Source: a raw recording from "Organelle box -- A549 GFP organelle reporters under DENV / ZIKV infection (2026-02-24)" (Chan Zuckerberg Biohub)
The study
Live human lung adenocarcinoma cells (A549), each well carrying one GFP-tagged organelle marker, were imaged in 3D every 6 h, uninfected or infected with dengue or Zika virus. The collection allows organelles to be compared across these conditions. For this marker there are 9 Zika fields, 9 dengue fields and 17 uninfected fields (two wells).

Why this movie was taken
It is one of the Zika fields, not chosen for what it shows. Left panel: GFP-RAB11A, a marker for recycling endosomes, as a maximum projection that may not span the whole cell depth; gamma 0.7, fixed contrast, brightest parts can saturate. Right panel: label-free phase of the same field, one plane. Spinning-disk confocal, 0.352 µm per pixel (each panel about 210 µm wide). Four frames, at 0, 6, 12 and 18 h after the first; filming began a few hours after virus was added, exact delay and dose not given. No channel reports which cells are infected. Cells can move, divide or detach unseen between frames. Bleaching, drift and focus are not corrected. Fields of one well may overlap and are not independent replicates.

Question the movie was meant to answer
Do the brightness and distribution of the RAB11A signal, or the shape and number of cells, change over 18 h in the Zika condition, and would any change differ from the uninfected fields?

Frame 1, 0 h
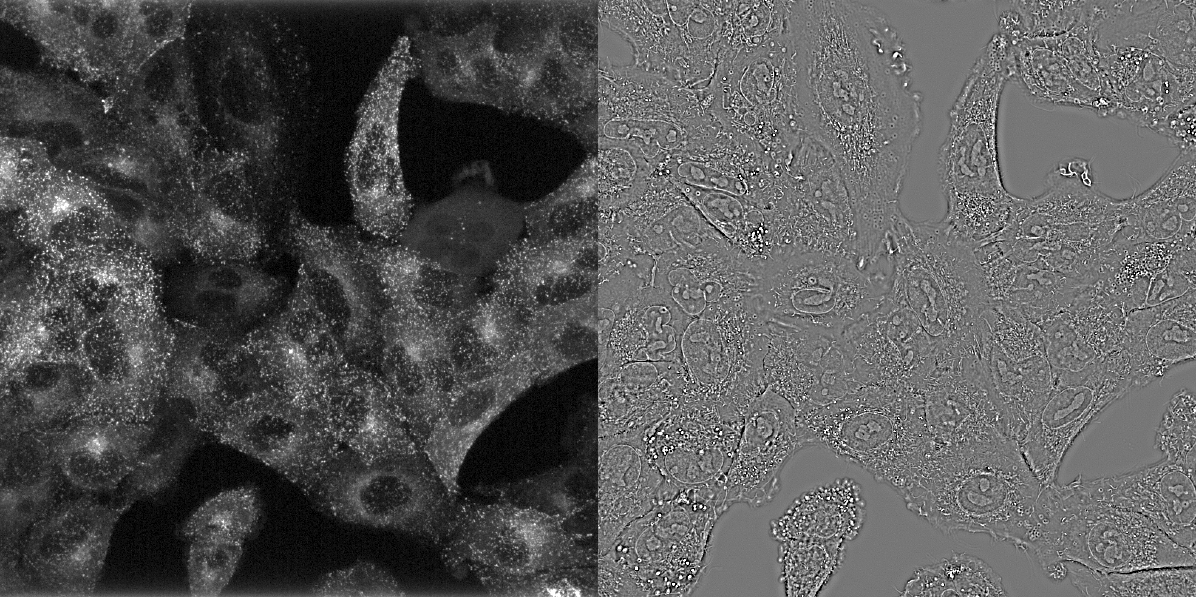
These A549 lung epithelial cells carry GFP-tagged RAB11A, a small GTPase that, when GTP-bound, sits on recycling endosomes. In other work, these membranes return internalised receptors such as transferrin's to the cell surface: dynein gathers them near the centrosome, while kinesins and myosin V carry vesicles outward. Zika enters by endocytosis, replicates on remodelled ER and leaves through the secretory pathway, so infection could disturb this traffic directly or through general stress. The experiment asks whether it does within 18 h.

At this point the recycling system looks well organised. Most cells hold many separate RAB11A puncta throughout the cytoplasm, and many also have a denser patch beside the nucleus, probably the pericentrosomal recycling compartment. Nuclei largely exclude the signal. Brightness varies widely between neighbours, and a few cells show mostly diffuse GFP with few puncta; uneven expression of the tag could explain this, and it does not identify infected cells. In phase, most cells are flat and spread in a patchy sheet with open gaps, with clear nuclei and nucleoli; some are packed with refractile granules, possibly lipid droplets or vacuoles. I see no widespread rounding or detachment. Because virus was added hours ago, this is an early reference rather than an uninfected baseline.

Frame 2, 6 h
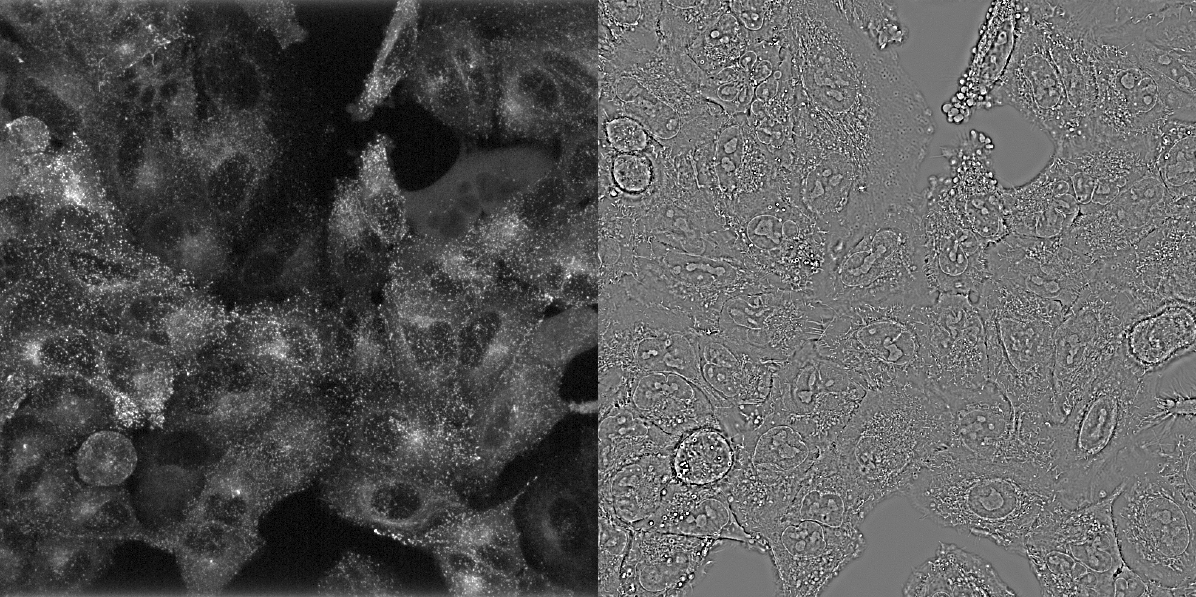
The A549 cells are still migrating and spreading, and bare substrate falls from about 11% to 5% of the field, most clearly along the lower right. Growth may contribute: a pair of rounded cells, each about 14 µm across, lies side by side at the left, probably recent daughters, and a single cell about 20 µm across has rounded up in the lower left. Mitosis explains these well, but I see no clear chromosomes, so early detachment or death remains possible for the single cell. Another refractile, raised cell lies at the right margin. Where one elongated cell had bridged the gap, two tapered ends now face each other, both blebbed; division, retraction or neighbours moving in could each produce this.

The recycling system keeps its layout, with scattered RAB11A puncta and denser patches beside many nuclei. The brightest regions are about a tenth dimmer, while the typical signal within cells is unchanged. Uniform bleaching would dim both, so spreading, thinning or exchange of the brightest cells explains this better, and loss of RAB11A is not needed. The mostly diffuse cell persists, now more spread and with several round shadows in its GFP, perhaps extra nuclei or large vacuoles. Nothing here is specific to Zika.

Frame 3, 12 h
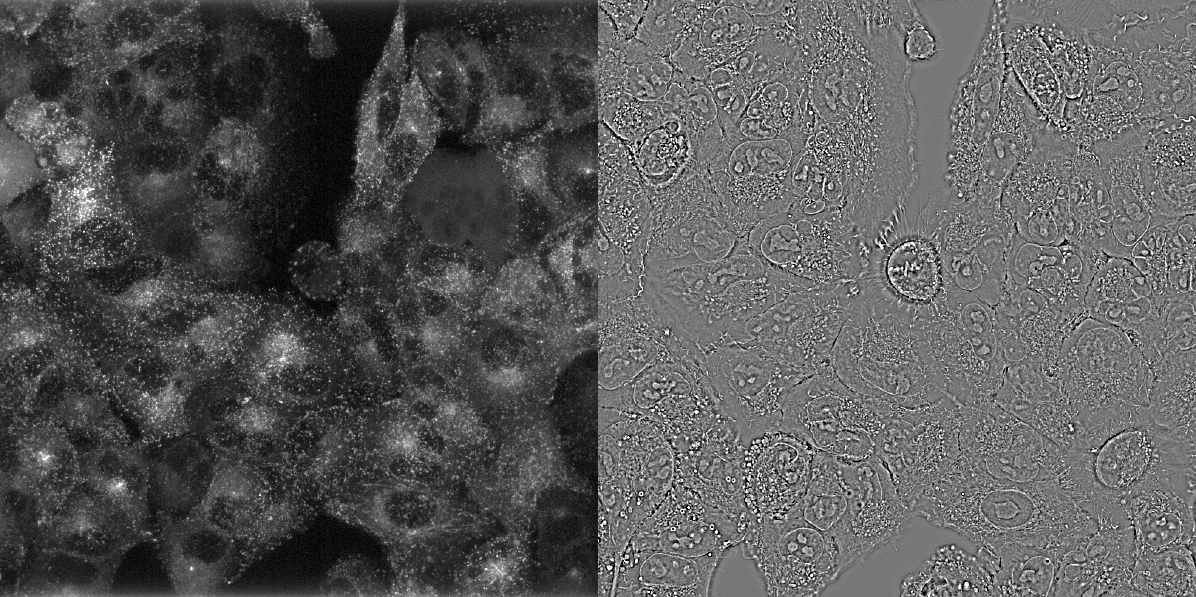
The A549 cells keep dividing and closing the sheet. A cell at the edge of the central gap has rounded up, still anchored by a fringe of retraction fibres, and a dense bar across its middle is probably a metaphase plate. It lacks the usual one-sided RAB11A patch, and its brightest puncta lie near the cortex. Mitotic microtubule reorganisation could disperse them, though recycling endosomes in human cells still carry centrosome proteins at metaphase in other work [PMC8933627], so links to the poles may persist unseen here.

The large cell that was round in the lower left at 6 h is gone. Two spread cells with compact RAB11A spots now lie there. The nearer, with a small nucleus, may be a daughter; the other resembles a large-nucleus neighbour that already had a compact spot at 6 h. Division is therefore possible but not shown, and detachment is not excluded. The two blebbed ends have given way to elongated, spread cells, so that blebbing was probably transient.

The rounded pair at the left is also gone. A granular, refractile cell with round, vesicle-like GFP bodies lies beside its place, perhaps one of the two failing to spread, next to a flat cell with bright, mostly diffuse GFP. Elsewhere the pericentrosomal patches and scattered puncta persist, and the original diffuse cell remains diffuse. Some cells are heavily granular, as at 0 h. Zika causes ER-derived vacuoles in several other cell types [PMC7697661], but granules alone do not identify that here.

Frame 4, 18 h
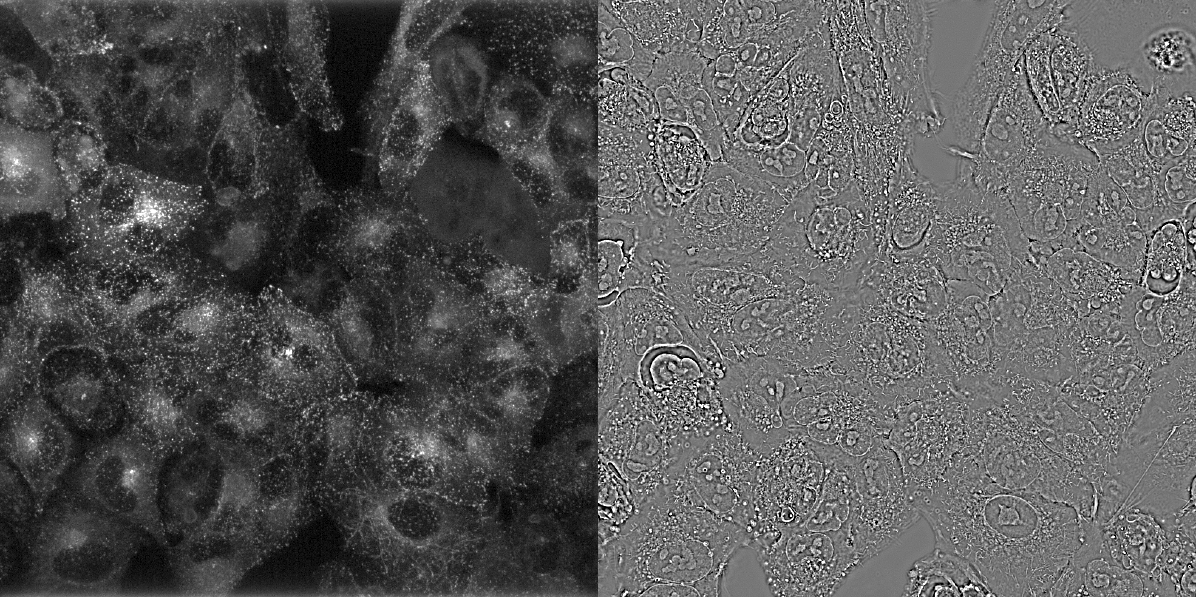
Several A549 cells now look abnormal, and this is the main change since 12 h. A cell at the left carries a clear crescent around a smooth dome holding nucleolus-like bodies; others at the left edge, upper left and right edge have clear caps or halos inside a refractile rim. Large vacuoles, detachment from neighbours or one cell enclosed in another could each produce this. A granular rounded cell at the upper right, out of focus above the sheet, may be dying. Strongly refractile or granular texture rises from about 8% to 15% of the cell area, but there is no widespread loss.

The central gap closes at its lower end, where spread cells cover the mitotic cell's former position, consistent with completed division although I cannot identify daughters. Its upper part stays open. There an elongated cell extends where a small rounded cell sat, with RAB11A puncta reaching its tip, so outward transport probably continues.

RAB11A does not gather generally: compact patches are no commoner than before. The brightest cell at the left has a dense cluster between two nuclear shadows, but it already had one at 0 h. A cell below the former gap does have a tighter spot, and the bright, diffuse cell at the left edge now shows a central patch. Cell-cycle stage or reshaping could explain these. The original diffuse cell remains diffuse. The refractile change exceeds what comparable uninfected fields show, but without infection labelling its cause is open.

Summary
GTP-bound RAB11A sits on recycling endosomes, which return internalised receptors to the plasma membrane. In other work, dynein gathers these membranes near the centrosome, while kinesins and myosin V carry vesicles outward. That balance probably explains the mix of perinuclear patches and scattered puncta in most of these A549 cells at every time point.

At 0 h the cells formed a patchy sheet with wide gaps. Bare substrate then fell from about 11% of the field to 5, 3 and 2%. By 6 h one large cell and a smaller pair had rounded, and the brightest regions were dimmer while typical cells were not. At 12 h a cell in probable metaphase held RAB11A puncta near its cortex. By 18 h spread cells covered its position, although part of the upper gap and a lower gap stayed open. The main late change was in cell shape: several cells carried clear crescents, halos or granules, and one at the upper right may be dying, without widespread loss.

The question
RAB11A brightness and layout give no clear Zika effect. Mean signal per cell area falls about 12% over 18 h, within the 3 to 14% fall in four uninfected fields from two wells; another Zika field of this well falls about 26%. Compact patches become sparser per cell area here and in every comparison field, so there is no general clustering. Cells cover more of the field, as in the controls, which started sparser; I did not count cells.

Cell shape does differ. Strongly refractile or granular texture rises from about 4 to 15% of cell area here, and from 10 to 21% in the other Zika field, but ends at 2 to 4% in the four uninfected fields, including one equally confluent. Crescents and dying cells recur in the other Zika field. This suggests an infection effect, but both Zika fields share one well, started denser, and infected cells are unmarked, so it is an association. In other work, wild-type A549 cells kept their confluency for 6 days after low-dose Zika [PMC7349056], so death here should not be assumed.

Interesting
1. One large cell shows mostly diffuse GFP at all four times. Its RAB11A may be largely GDP-bound and cytosolic, or its tag damaged. It shows about three round GFP shadows at 0 h and more at 6 h, so it may be multinucleate or vacuolated. The pattern is clear, the cause unknown. Test: staining for endogenous RAB11, DNA and transferrin recycling in such cells, plus a blot of the line for cleaved GFP.

2. Compact RAB11A spots sit beside several nuclei at all four times. Of two at 12 h in the place of an earlier rounded cell, one probably belongs to an old neighbour, so regathering at centrosomes after division is only a guess. Test: image every few minutes with centrosome and cell-cycle reporters, then inhibit dynein.

3. At 18 h a smooth dome with nucleolus-like bodies and a clear crescent lies at the left, and its GFP shows a dark ring around a RAB11A-bearing centre. It could be a nucleus pressed by a large vacuole, as Zika's ER-derived vacuoles might do [PMC7697661], or a cell within a cell, where a large vacuole surrounds the inner cell and the host nucleus is crescent-shaped [PMC10907354]. Confidence in either is low. Test: 3D membrane, ER and nuclear imaging with viral envelope staining, counting such cells in all Zika, dengue and uninfected fields.

